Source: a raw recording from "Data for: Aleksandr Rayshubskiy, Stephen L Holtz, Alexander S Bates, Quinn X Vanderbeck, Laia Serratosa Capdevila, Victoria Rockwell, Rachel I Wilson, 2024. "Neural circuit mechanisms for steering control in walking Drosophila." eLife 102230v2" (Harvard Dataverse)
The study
The work concerns neural control of steering in walking Drosophila. This part of the deposit holds 177 two-photon trials of the central complex from four experimental and four control flies. Folder and file names suggest puffs (presumably ATP) meant to activate P-EN1 neurons through the channel P2X2 while E-PG compass neurons are imaged; controls seem to lack the P-EN1 driver. All this is inferred.

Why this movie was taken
It is one experimental trial of the collection, not chosen for what it shows. The living fly is probably tethered on a ball; walking is not shown. Top: green is channel 1, inferred GCaMP6f in E-PG neurons (brighter when calcium rises); magenta is the red detector, source unknown. Bottom: green dF/F of the same field, black-red-yellow-white for 0 to 2.9, relative to each pixel's 20th percentile. The neuropil is not named; orientation and scale are unknown. 250 frames, 0.2421 s each, cover 60.5 s. Inferred puffs: 4.1, 11.1, 25.4, 34.1 and 52.5 s; substance, dose and site are unrecorded. Each frame averages 3 volumes of 16 planes, so depths overlap; smoothed, no motion correction, so brain movement can also change dF/F.

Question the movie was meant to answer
Does the green signal change in level or position over the trial, and is any change related in time to the puffs?

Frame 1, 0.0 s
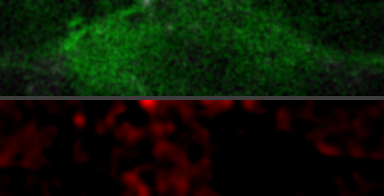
The tissue is probably central-complex neuropil, where E-PG compass neurons report calcium through GCaMP6f. In other studies, E-PG arbors tile the ring-shaped ellipsoid body and project to the protocerebral bridge. Recurrent excitation and broad inhibition confine their activity to one bump in the ring, which tracks the fly's heading and appears as paired peaks in the bridge. P-EN1 neurons carry heading and turning signals from the bridge back to the ellipsoid body with an angular offset, so extra drive to them can push the bump round. If the inferred design is right, ATP puffs will open P2X2 channels in P-EN1 cells, and E-PG neurons will show whether the compass is displaced and then recovers.

Before the first inferred puff at 4.1 s, the E-PG population is near its low baseline. GCaMP marks a broad, arched neuropil, brighter on one flank, but this may reflect arbor density, expression or depth as much as calcium. The dF/F is weak and patchy, mostly in the middle of the neuropil, while much of the dimmer flank is near or below its own baseline. Faint patches also lie outside the arch, so noise contributes, and no compact bump can be assigned. One frame cannot reveal a heading.

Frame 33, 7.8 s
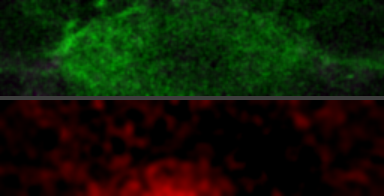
E-PG activity probably jumps along the ring to a neighbouring sector just after the first inferred puff and then returns, as a briefly displaced bump would. Before the puff, mid-arch cells at the border of the field hold a weak GCaMP dF/F of about 0.2 to 0.3, so a faint bump may already sit there. By 4.4 s, about 0.3 s after the 4.1 s puff, the border end of the dimmer flank rises from baseline to about 0.5; at 4.6 s it averages about 0.7 and outweighs the mid-arch. It falls to about 0.2 by 5.1 s. After a weaker flicker near 5.6 to 5.8 s this border sector returns to baseline, while mid-arch cells strengthen to about 0.7 at 6.8 s and are still active at 7.8 s.

P2X2 current in P-EN1 cells could excite the border E-PG neurons, and recurrent excitation with broad ring inhibition could let the original sector win again once that drive ends. From one pairing, a spontaneous turn out and back remains possible, and part of the bump may lie outside the field. The thin process bordering the brighter flank is raised early and fades as the brain settles into place, so that change is probably movement.

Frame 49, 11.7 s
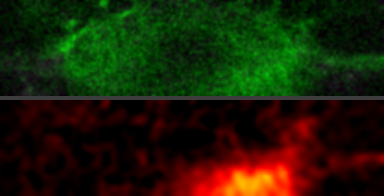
E-PG neurons at the border end of the formerly dim flank fire again, about twice as strongly, just after the second inferred puff. The mid-arch focus had mostly faded by 8.5 s, leaving weak, changing patches there and at the border. At 10.9 s the flank is still near baseline; by 11.4 s, about 0.3 s after the 11.1 s puff, border GCaMP dF/F averages about 1, and by 11.7 s about 1.5 with peaks near 2. A weaker rise runs up the flank and along the process leaving it.

The opposite flank does not rise and its outline stays in place, so lateral brain movement is an unlikely cause. P2X2 channels open within milliseconds, so a rise beginning this soon fits P-EN1 cells exciting E-PG neurons, with ring inhibition probably restricting the response. Whether an existing weak bump jumped here, a new one formed, or one entered from outside the field cannot be told. The same sector rose with the same delay after the 4.1 s puff, so the puffs probably engage a fixed set of P-EN1 cells. A turn coinciding with both puffs is less likely but not excluded. Why this response is larger is unknown, since dose and walking are not recorded.

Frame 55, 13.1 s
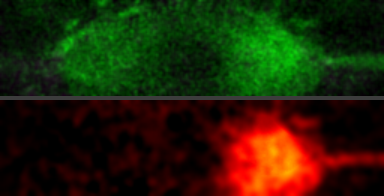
E-PG activity does not simply decay after the puff response: it dips, recovers and shifts along the same flank, as a moving compass bump would. The first surge falls by nearly half, from about 1.5 at the border to about 0.9 by 12.1 s, so the sector quietens without falling silent. GCaMP dF/F rises again from 12.4 s, still strongest near the border at 12.6 s. By 13.1 s it is centred higher on the flank and farther out, while the border sector has dimmed relative to it and the opposite flank stays near baseline.

The advance through adjoining arbors suits P-EN1 drive handing excitation to neighbouring E-PG cells, with broad inhibition keeping the rest quiet. No new puff accompanies the recovery, so lingering ATP, recurrent excitation or a turn by the fly could each sustain it. The dip may be a real lull or the bump briefly leaving the imaged region. The process leaving this flank brightens with it, probably because it carries neurites of the active cells.

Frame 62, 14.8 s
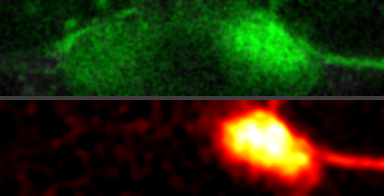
E-PG activity consolidates into a single strong, sharply bounded bump as it climbs the flank. Between 13.1 and 13.6 s, GCaMP dF/F intensifies in the flank's middle and the border sector starts to fade. The level then roughly holds until 14.3 s, before stepping up to near the top of the scale by 14.6 s. By 14.8 s the peak lies higher and nearer the arch's crown, while the border sector is much dimmer and the opposite flank remains near baseline.

Gain at the leading side with loss behind supports a travelling bump. Recurrent excitation probably amplifies the favoured E-PG cells while ring inhibition silences those left behind. The process leaving the flank and a short strand above it brighten too, probably carrying calcium signals in neurites of active cells; the former also shifts slightly, so minor brain movement may contribute.

Activity is still growing 3.7 s after the puff, beyond GCaMP decay. Network self-excitation, lingering ATP or a turn could sustain it.

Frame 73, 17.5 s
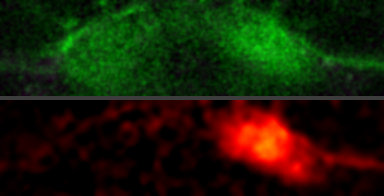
The E-PG bump stops travelling, peaks and then weakens in place, so the compass changes its level of activity more than its position. GCaMP dF/F reaches the top of the scale by 15.3 s, 4.2 s after the puff, and spreads slightly toward the crown. It stays near that level until 16.0 s, though clipping hides the exact peak. It drops quickly by 16.5 s, then declines to about 1.3 to 1.5 by 17.5 s, still in the same flank. The process leaving the flank dims in parallel, as expected if it carries neurites of these cells.

Excitation is probably being withdrawn from the active E-PG cells without another sector winning: the opposite flank stays near baseline, although a competitor could lie outside the field. Fading P-EN1 drive as ATP clears would fit. So would slower walking or turning, because in other studies bump amplitude falls when flies are less active. The remaining signal is probably reduced firing plus GCaMP decay.

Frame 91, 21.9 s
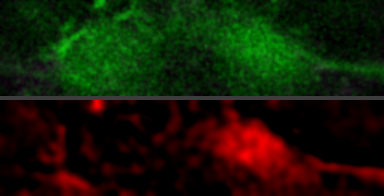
The E-PG bump holds its sector but loses strength unevenly, so the compass appears to stay put while its drive wanes. GCaMP dF/F first rebounds to nearly 2 at 18.2 s, drops by 19.0 s, fluctuates around 1.2 to 1.4, and reaches about 1 by 21.9 s, 10.8 s after the puff. The rebound cannot be indicator decay; these cells probably fired again. Recurrent excitation could sustain the bump as any ATP drive fades, while ring inhibition keeps rivals quiet. Changing walking or turning could also set its amplitude.

At 19.7 and 21.9 s, the whole outline shifts slightly toward the field's lower border, and patches flare along the edges of the opposite flank. That is probably brain movement, not a rival bump, and it may contribute to the bump's hollow centre at 19.7 s. The process leaving the active flank shifts too and brightens as the bump weakens, so I trust its dF/F less as a sign of activity than earlier notes did.

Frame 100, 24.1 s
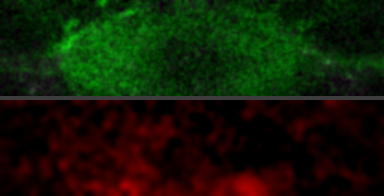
The E-PG bump leaves its long-held sector without a new puff, first shifting down the flank to the border end rather than simply switching off. It brightens briefly at 23.1 s, when mid-flank GCaMP dF/F rises from about 0.85 to 1.25. The brain makes its largest sudden shift at that moment; the rise remains when the sideways shift is allowed for, but a depth change could contribute. Mid-flank activity then falls to about 0.5 by 23.6 s and to baseline by 24.1 s. Meanwhile the border sector, almost silent before, holds about 0.4 to 0.6 from 23.1 to 24.1 s, and the mid-arch and the border end of the opposite flank rise to about 0.25 and 0.4.

E-PG firing in the old sector must therefore stop quickly while other cells take over, which is what ring inhibition should do when a bump moves. At 24.1 s two weak foci are present, one at the border of the old flank and a broader one in the opposite flank, so the bump may be splitting or handing over as well as sliding. A turn by the fly is a likely cause, or the bump may have lost its recurrent support. Its main part may lie outside the field. The last puff was 13 s earlier, and the 25.4 s puff cannot be the cause.

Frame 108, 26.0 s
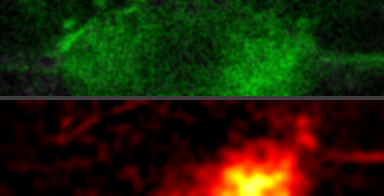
The third inferred puff brings E-PG activity back to the border end of the long-held flank, this time from a bump that had moved to the opposite flank. Mid-flank cells are at baseline when a weak, broad focus of about 0.5 appears in the opposite flank and mid-arch at 24.3 s. It settles near the field border by 24.8 s and has eased, without vanishing, by 25.3 s. With the earlier shift through the border sector, this looks like one weakened bump changing sector.

By 25.8 s, about 0.3 s after the 25.4 s puff, GCaMP dF/F averages about 1.3 at the border of the old flank. By 26.0 s it is near 1.9, with peaks well above 2, and spreads up the flank, while the opposite flank falls back to baseline. Three puffs have now recruited the same sector with similar delay, which strengthens the puff link. ATP probably reaches a fixed subset of P-EN1 cells, whose E-PG targets win through local excitation and ring inhibition. A coincident turn is less likely, though not excluded. The process leaving this flank brightens too, but edge changes elsewhere suggest slight movement.

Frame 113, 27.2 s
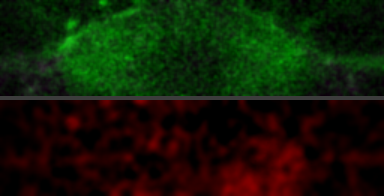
The puff-evoked E-PG activity ends almost as fast as it began: these cells probably fire a short volley and then stop, without launching a travelling bump. GCaMP dF/F stays above 2 at the border sector until 26.2 s, spreading slightly outward and up the flank. It then drops to about 1.6 by 26.5 s, below 1 by 26.7 s, and to a diffuse remnant near 0.5 by 27.2 s, 1.8 s after the puff. The response fades largely in place, at a rate that GCaMP6f decay after firing stops could explain.

The 11.1 s response also dipped after its first surge, but had recovered and begun to climb by this delay. The direct P-EN1 drive is therefore probably brief, which weakens lingering ATP as the reason for that earlier prolonged bump; recurrent excitation or turning fits better. The opposite flank gains no compact focus, so no successor is visible, though one could lie outside the field. The exiting process dims in parallel, again suggesting neurites of these cells, although the flank's outline changes slightly and movement may contribute.

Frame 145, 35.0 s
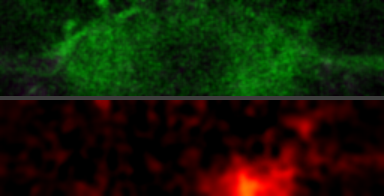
E-PG activity re-forms as a weaker bump higher on the same flank, fades, then returns to the border sector just after the fourth puff. GCaMP dF/F climbs from the border remnant by 28.4 s to a mid-flank focus slightly above 1 at 29.9 s, 4.5 s after the 25.4 s puff. It weakens to about 0.7 at 31.1 s, holds until 32.3 s and nearly vanishes by 33.8 s. My previous note was therefore too quick to say that no travelling bump followed.

Border recruitment, a lull, then a higher bump also followed the 11.1 s puff. P-EN1 drive probably starts the sequence and E-PG recurrence carries it on, though turning could contribute.

The border sector fires within about 0.3 s of the 34.1 s puff, peaks near 2 at 34.7 s, and by 35.0 s is already falling, at about 1.5, while mid-flank stays low. This fourth recruitment of one sector, from a near-baseline flank, favours a fixed set of activated P-EN1 cells. The separate patch on the outer flank has also appeared with the volleys after the 11.1 and 25.4 s puffs, so it probably includes neurites of the recruited cells, although the outline changes slightly there.

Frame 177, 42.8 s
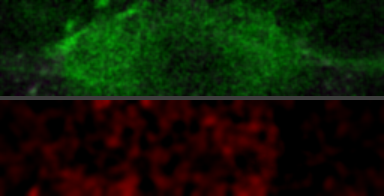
E-PG cells again fire only a short volley to the puff, and this time almost no bump follows. The border sector, at about 1.5 at 35.0 s, is down to a faint remnant by 36.2 s, 2.1 s after the 34.1 s puff, a fall that GCaMP6f decay could explain if firing stopped promptly. A weak, diffuse rise near 0.5 returns there at 37.7 to 38.9 s, fades by 40.1 s, and a similar one lies higher on the flank at 41.5 s.

This is at best a faint echo of the later bumps, which have shrunk from near 2.9 to about 1 to about 0.5 over three puffs, although the initial volleys stayed comparable. P-EN1 drive therefore probably recruits the sector reliably, but whether E-PG recurrence sustains a bump depends on network state, perhaps on how much the fly is walking. My earlier idea that the puff starts a set sequence is weakened. At 42.8 s the patches are scattered, and the abrupt outer edge follows a shifted outline, so movement contributes.

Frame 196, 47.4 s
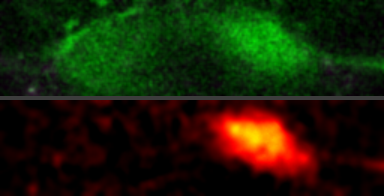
E-PG cells in the middle of the long-held flank ignite into a strong bump with no puff to trigger it: the last was 13.3 s earlier and the next is 5.1 s away. Activity is weak and unsettled beforehand. Between 43.7 and 44.8 s faint foci flicker both in the opposite flank and in the upper part of the long-held flank, neither averaging above about 0.3, so neither sector wins. Near 45.9 s the border and mid-flank rise faintly together, partly during a brief brain shift. Mid-flank cells then hold about 0.4 to 46.9 s, while the border falls silent. They reach about 0.7 at 47.1 s and about 1.4, with peaks close to 2, at 47.4 s, while the opposite flank is near baseline.

A slow gathering and then a steep rise would suit recurrent excitation amplifying a small advantage while ring inhibition suppresses rivals. The fly may have begun walking or turning. The outline barely moves during the steep rise, so this is calcium.

This bump forms without a border volley like those that followed the earlier puffs. The earlier mid-flank bumps may therefore also have been largely spontaneous, as I allowed; the short border volleys remain the better evidence for P-EN1 drive.

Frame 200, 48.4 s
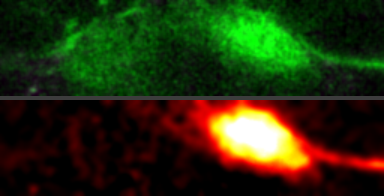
The E-PG cells of this flank keep raising their firing, so the unprompted bump grows to full strength in place. GCaMP dF/F climbs from about 2 to roughly 2.6 by 48.1 s, then steps up by 48.4 s, when much of the mid-flank exceeds 2.9 and clipping hides the peak. GCaMP6f would level off within a few hundred milliseconds of steady firing, so a second-long climb suggests recurrent excitation is still building, or drive from a turn or faster walking is increasing. The bump widens a little toward the crown and the border end, without moving its centre.

The opposite flank stays near baseline and does not measurably dim as the bump grows. Ring inhibition may be keeping it silent, but cells that are already quiet have little calcium left to lose, so this does not test inhibition. The process brightens with the bump.

The network can therefore reach this level 14.3 s after a puff, so the strong bump at 14 to 16 s need not have been puff-driven either.

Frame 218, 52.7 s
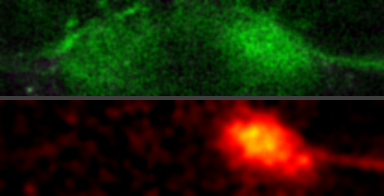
The E-PG bump holds its sector for over four seconds while its strength fluctuates and then ebbs, so the compass position looks stable even as its drive changes. GCaMP dF/F drops from above 2.9 to about 2.5 by 49.1 s, stays near that level, and recovers to about 2.9 at its core at 51.3 s. It then falls to about 2.2 by 52.0 s and 1.7 by 52.7 s. The plateau far outlasts GCaMP6f decay, so these cells keep firing, probably through recurrent excitation, while ring inhibition keeps the opposite flank near baseline. The exiting process dims with them.

The final decline begins before the 52.5 s puff, so the puff did not start it; slower walking or turning could have. The frame at 52.7 s practically coincides with the puff, because the labels run slightly late by now, and the border sector shows only a faint rise, to about 0.2. Earlier responses took about 0.3 s to become clear, so this says little yet about P-EN1 drive. The test now is whether that drive can recruit the border while a bump already occupies the same flank.

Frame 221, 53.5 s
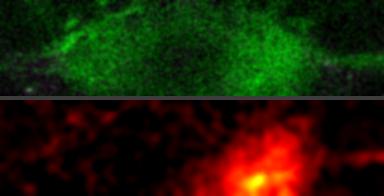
The fifth puff answers the test: P-EN1 drive probably can recruit the border sector while an E-PG bump already occupies the flank, and activity shifts toward that sector. By 53.0 s, about 0.3 s after the puff once the label lag is allowed for, the border reaches about 1.6 dF/F while mid-flank cells are still active. By 53.2 s the border exceeds 2.2 and outweighs the old centre. By 53.5 s it has eased to a focus near 2, and the upper flank has dropped below 1.

For a moment both sectors are active, so the bump may have slid through adjoining arbors, or a new peak may have grown as ring inhibition silenced the old one; the two lie too close to separate. The mid-flank was already fading, so the puff need not explain all of its loss. The opposite flank stays in place and low, and the exiting process does not move with the bump, so brain movement is unlikely to explain this, despite slight outline changes.

This is the fifth recruitment of one sector at a similar delay, which makes a coincident turn less likely. The drive draws activity to this sector from mid-flank here, and from the opposite flank after the 25.4 s puff, so it probably acts on a fixed place in the ring rather than rotating the bump in one direction.

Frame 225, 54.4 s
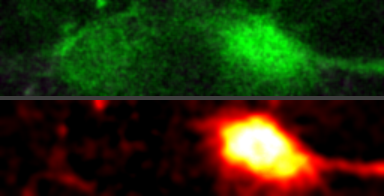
The E-PG bump escapes the border sector within about a second and re-forms at full strength near the mid-flank position it held before the puff. The puff-recruited cells lose their drive first: border GCaMP dF/F drops from near 2 at 53.5 s to about 1.3 by 53.7 s, and by 53.9 s only a diffuse level near 1 spans the flank. Mid-to-upper flank cells then ignite, reaching 1.7 to 2 at 54.2 s and clipping above 2.9 at 54.4 s, while the border stays low.

The short P-EN1 drive has probably ended, letting recurrent excitation rebuild a bump as ring inhibition suppresses the border. In other work, flies whose visual surroundings were suddenly rotated made compensatory turns back to their goal heading (PMC10881397); a similar correction could be happening here, but walking is unseen. Activity also went back to its previous place, the mid-arch, after the first puff, though more weakly. It did not return to the opposite flank after the 25.4 s puff, so return is not the rule.

The opposite flank's outline changes and the exiting process shifts, indicating brain movement, but the flank's raw GCaMP rise is too large for that alone.

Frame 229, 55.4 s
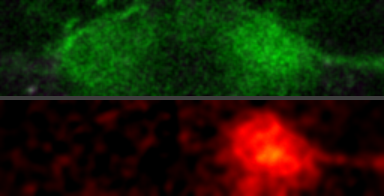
The re-formed E-PG bump peaks and then loses its drive within about a second, fading in place. At 54.7 s GCaMP dF/F clips above 2.9 over a wider part of the flank, spreading toward the crown. It eases by 54.9 s, drops to about 1.4 to 1.9 by 55.2 s, and reaches about 1 by 55.4 s, with a small core near 1.4. GCaMP6f decay could explain most of this fall if firing dropped sharply.

The remnant's core lies slightly nearer the border, where a faint rise appears, but uneven decay or the slight outline change could do that; no new bump forms. The opposite flank stays near dF/F baseline, and the process dims with the bump, as neurites of these cells would.

Recurrent excitation therefore did not hold this peak, unlike the plateau of 48 to 52 s. The rebound may have been a transient overshoot as P-EN1 drive ended, or a brief turn or bout of walking.

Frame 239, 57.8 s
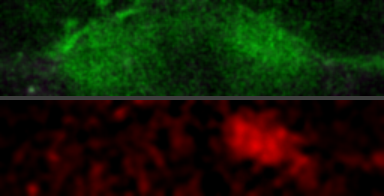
The E-PG cells of the mid-to-upper flank fire again before their bump is fully gone, then lose drive once more, so the compass keeps its position while its strength pulses. GCaMP dF/F sinks to about 0.8 to 1 by 55.9 s, stays near 1 at 56.1 s and climbs to about 2 by 56.6 s, 4.1 s after the puff. It then falls to about 1.6 at 57.1 s, 1.2 at 57.3 s and 0.7 by 57.8 s, a slower fall than GCaMP6f decay alone would give, so firing probably tapers rather than stops.

The border sector stays low throughout: P-EN1 drive displaced the bump only briefly and left no visible lasting offset. Recurrent excitation probably keeps favouring these cells, while walking or turning could set the pulses. A second surge makes my idea of a single overshoot after P-EN1 drive less adequate. The exiting process brightens and dims with the bump, and the opposite flank stays patchy and near baseline, so slight outline changes cannot explain the pulse.

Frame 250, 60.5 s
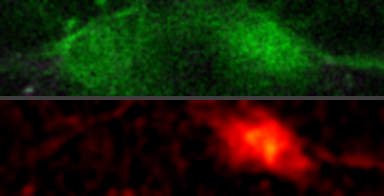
The mid-to-upper flank E-PG cells fire for a third time since their bump re-formed, so the compass ends the trial pulsing within one sector. GCaMP dF/F sinks to about 0.3 to 0.5 at 58.3 s, climbs over about 1.5 s to about 1.8 by 59.8 s, 7 s after the puff, and is near 1.5 at 60.5 s. The border sector does not lead this rise, and brief P-EN1 drive is unlikely to last so long. Recurrent excitation, perhaps modulated by walking or turning, is likelier. The opposite flank stays near baseline, as ring inhibition would predict, and the brain hardly moves during the pulse.

Across the trial, E-PG activity changes in level and position. All five puffs are followed by a rise in the same border sector that is clear within about 0.3 s and peaks at about 0.5 s; the first is the weakest. These rises are probably P-EN1-driven. Later mid-flank bumps do not require a puff. Timing alone cannot exclude a mechanical or sensory effect of the puff.

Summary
E-PG neurons probably form a compass here: in other studies, recurrent excitation sustains one activity bump, broad inhibition suppresses rivals, and P-EN1 input shifts it. GCaMP dF/F began weak, mostly mid-arch. After the 4.1 s puff, E-PG cells at the border end of one flank rose briefly at 4.4 to 4.6 s, and activity then returned to mid-arch. After the 11.1 s puff the same border cells fired much more strongly by 11.4 to 11.7 s. Activity dipped, climbed the flank, peaked near 15 to 16 s and persisted until about 23 s, when it shifted to the border and left the mid-flank; a weak focus then sat in the opposite flank at about 24.3 to 25 s. The 25.4 and 34.1 s puffs were followed by short border volleys and then weaker activity. At 47.4 s a strong mid-flank bump formed without a puff and lasted until the fifth. After the 52.5 s puff, activity moved to the border by 53.2 s, returned to mid-flank by 54.4 s, then pulsed there until 60.5 s. Recurrence probably sustained these bumps, while unseen walking may have modulated them.

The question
The green signal changes in both level and position, and part of the change is tied to the puffs. E-PG calcium goes from near baseline to above 2.9 dF/F (15.3, 48.4, 54.4 s), moves within one flank (11.7 to 14.8 s; 53.0 to 54.4 s) and briefly occupies the opposite flank (24.3 to 25 s). All five puffs are followed by a rise in the same border sector, clear within about 0.3 s and peaking about 0.5 s after the puff, at mean dF/F of 0.7, 1.5, 1.9, 1.5 and 1.8. Shifting the puff times at random matched this in fewer than 1 in 100 trials. The 47.4 s bump shows that large rises also occur without a puff, so the link holds for the border volleys, not for every bump. Three other experimental trials, one from this fly and two from other flies, also responded to each puff (13 of 13). Two trials of one control fly showed no comparable response to 18 puffs, although spontaneous bumps appeared in one. This favours P-EN1 drive over a mechanical or sensory effect, but only one control fly was compared, the genotypes and puff times are inferred, walking is absent, and movement affects some edges.

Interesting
First, the puffs draw activity to one place from different starting points: mid-arch at 4.1 s, the opposite flank at 25.4 s and mid-flank at 52.5 s. The ATP probably reaches a fixed subset of P-EN1 cells, so the drive attracts the bump to a location rather than rotating it by a fixed angle. I am fairly sure of the place, less of the mechanism. Moving the pipette along the protocerebral bridge should move the target sector if this is right.

Second, what follows a volley varies: a strong flank bump after 11.1 s, almost none after 34.1 s, and a return to the previous place after 4.1 and 52.5 s but not after 25.4 s. The circuit may retain a heading estimate, visual input may restore it, or the fly may turn to correct it; network state may decide whether recurrence sustains activity. Another trial of this fly also shows activity moving back toward its earlier sector after some puffs. Repeating puffs in darkness, with the whole compass imaged and walking recorded, would separate these.

Third, the bump pulses in place from 54.4 to 60.5 s, with peaks near 54.5, 56.6 and 59.8 s. I am fairly sure of the pulses, which remain after correcting for brain shift, but not of a rhythm. Walking bouts or recurrent dynamics could produce them; longer recordings with behaviour could distinguish these.

